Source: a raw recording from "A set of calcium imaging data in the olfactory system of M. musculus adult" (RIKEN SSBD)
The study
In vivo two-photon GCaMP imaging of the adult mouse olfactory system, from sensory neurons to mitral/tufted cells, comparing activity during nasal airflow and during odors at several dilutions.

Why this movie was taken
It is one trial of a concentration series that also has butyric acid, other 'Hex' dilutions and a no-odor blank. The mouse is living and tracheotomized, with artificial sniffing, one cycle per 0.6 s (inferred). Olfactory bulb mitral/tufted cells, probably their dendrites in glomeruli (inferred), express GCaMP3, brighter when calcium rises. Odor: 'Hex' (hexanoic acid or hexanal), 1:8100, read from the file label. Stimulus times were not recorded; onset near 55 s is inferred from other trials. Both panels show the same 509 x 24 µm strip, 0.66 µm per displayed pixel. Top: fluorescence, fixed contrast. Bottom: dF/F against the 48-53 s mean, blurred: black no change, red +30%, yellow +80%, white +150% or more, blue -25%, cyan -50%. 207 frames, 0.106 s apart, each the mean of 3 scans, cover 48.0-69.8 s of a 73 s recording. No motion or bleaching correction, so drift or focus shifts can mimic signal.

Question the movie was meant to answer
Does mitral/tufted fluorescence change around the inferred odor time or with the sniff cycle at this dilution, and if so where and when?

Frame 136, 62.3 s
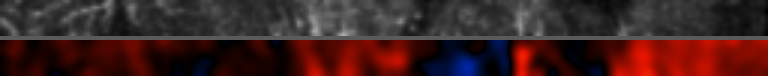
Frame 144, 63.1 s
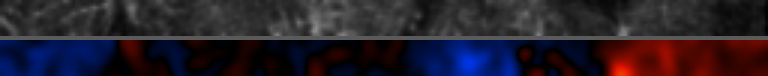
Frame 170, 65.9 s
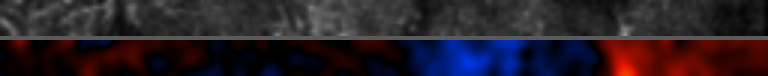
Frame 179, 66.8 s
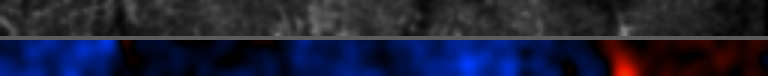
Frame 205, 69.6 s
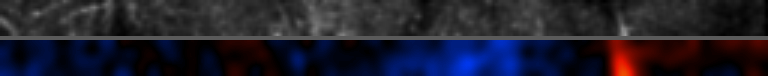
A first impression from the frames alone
Output neurons lose both standing calcium and sniff rhythm for over 7 s after a weak odor. Seen: after the odor response this tissue crosses below baseline near 62.2 s, settles about 11-15% below, and shows no 0.6 s rhythm to the end, although it had one before the odor and its neighbours keep theirs. Slow focus drift or bleaching should leave the rhythm. Known: mitral/tufted cells can be inhibited after excitation. Inference: a silenced state lasting about as long as the response itself suggests long-lasting inhibition or a lasting drop in receptor input. From the notes, 1:2700 repeats it, the blank lacks it, and 1:100 leaves the domain raised and rhythmic instead. That dependence on concentration is hard to explain by receptor adaptation alone.

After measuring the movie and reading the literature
After an odor, a responding glomerulus goes quiet
In two trials in one mouse, a patch of olfactory bulb output dendrites strongly excited by a diluted odor dropped below its resting calcium level afterwards and almost stopped following the artificial sniff rhythm for at least 7 seconds, while patches beside it kept following it.

Three things come first because they cannot be tested here: the cause of the silence, its recovery, and whether it holds beyond one mouse with one trial per condition.

What is seen is clear. Before odor, artificial sniffing makes most of the strip pulse at 1.67 Hz, each region at its own phase. The Hex-responding core pulses at 7.3% of its mean. Odor raises it by about 190%. At offset it falls through baseline at 62.07 s and stays low to 69.8 s, with rhythm of 0.5-1.0%, close to the off-frequency null. The depth is uncertain: about -13% in the dF/F panel, -26% in the stretched gray panel. A lower mean would leave about 74% of the rhythm; 11% remains, while undriven neighbours keep 83-96% and the right-hand region gains.

Processing could not have made this. Averaging three scans, blur, gamma and contrast are applied identically before and after; no core pixel is clipped; displacement is negligible. The excerpt does hide recovery, and a small uniform focus change could add to the level drop.

The loss repeats in the core at 1:2700 (37 of 40 tiles, against 35 of 40 in the main movie, 0 of 40 in the blank and 1 of 40 at 1:100). Across all regions and trials, 4 of 14 strongly driven cases and 0 of 21 others show it. Excitation is therefore not sufficient. Loss occurred when a driven region also ended below baseline (4 of 5, the fifth borderline), and in none of the 9 that ended higher. That grouping is post hoc and its cases are not independent. Edge, driven strongly by Hex, and C, driven by butyric acid, are exceptions to any simple rule.

The first reader argued that a spared rhythm at 1:100 speaks against receptor adaptation. Phase removes that argument. Against regions B and C, the post-1:100 core rhythm lies near its odor-driven phase and far from its baseline phase, on a raised, declining level. Lingering odor is the likely reason (inference).

The economical account, also inference, is that standing activity of just-excited dendrites stops once drive ends, so there is nothing left for sniffing to modulate. Peripheral adaptation, bulb inhibition and lateral inhibition from a rebounding neighbour all remain open.

The nearest paper opened, PMC4585128, shows minutes-long loss of odor responses after 30 s of odor, attributed to the periphery. What remains new is the near-loss of odorless sniff rhythm with standing calcium. The likely source, Iwata et al. 2017, could not be read and may plot it.

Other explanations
Seat of the silence, shares of the best explanation:
1. Reduced sensory input (adaptation or after-hyperpolarization), about 50%. For: region-specific; PMC4585128 finds odor responses cut to about 70% a minute after 30 s of odor, attributed to the periphery. Against: at 60-62 s odor still modulates the core by about 24% of baseline. The 1:100 trial does not exclude it.
2. Bulb inhibition or intrinsic after-hyperpolarization, about 35%. For: tonic level removed quickly. Against: no input recording; 7 s is long for one synaptic event.
3. Lateral inhibition from the right-hand region, which rebounds at offset, about 15%. For: rebound largest where the core is silent (+39, +32 vs +15% at 1:100, early window). Against: it also rebounds in butyric acid (+16%) with the core raised.
Rivals to the explanation itself:
4. Cancellation of opposite-phase rhythms, under 5%: 2-s windows stay at 0.3, 0.9, 1.1, 1.1% with level below baseline, whereas decaying odor drive would cancel only briefly.
5. Focus, bleaching or display effects, under 5% for the rhythm; may add to the level drop (C also drifts to -9%).
6. Spontaneous state change, about 10%: the blank core swings +10 to -7% and its late rhythm dips to 4.6%, but no 7.2-s window is under 5.6%.
7. Another unidentified cause, remainder.

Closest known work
PMC4585128 (passages opened), nearest: 30 s of odor lowers later glomerular odor responses for minutes, attributed to peripheral adaptation. Same: history-dependent loss in excited glomeruli, GCaMP2 wide-field. Differs: tests odor pulses, not standing level or odorless airflow rhythm, and longer exposure.
PMC8474650 (passages opened): mitral/tufted adaptation to odor repeated at 6 s, more than input. Differs: odor responses again.
PMC8059884 (passages opened): suppressed M/T calcium usually comes with reduced glutamate drive. Differs: scored only to 0.5 s after odor.
PMC3578271 (passages opened): OFF and INHIBITED juxtaglomerular cells, inhibited neuropil. Differs: suppression during odor, often rapid return.
PMC7378796 (passages opened): M/T sniff-locking; no post-odor loss in passages read.
PMC6397952, PMC4672005, PMC3610170, PMC13116878 (passages opened): no matching result in passages read.
PMC3761593 (odor afterimage) not readable.
Left as new: region-confined, seconds-long near-loss of odorless sniff rhythm together with standing calcium after a brief odor.

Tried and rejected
- Scaling with the lower mean: would leave about 74%, 11% remains.
- Motion, duplicates, clipping.
- Phase cancellation.
- Off-frequency null: detects the rhythm in neighbours in the same frames.
- 'Rhythm spared at 1:100': rejected by phase against B and C; less clean against A.
- 'Any strongly driven region goes silent': rejected, 4 of 14.
- Blank as a flat control: rejected; its core keeps 75%, with slow swings.
Measurements against the reading: edge region, driven +220% in the main movie, gains rhythm and level; C in butyric acid, driven +78%, keeps 79%; central band partly regains rhythm; undriven C at 1:100 keeps only 61%; main core post amplitude 0.6% just exceeds the 0.45% null.

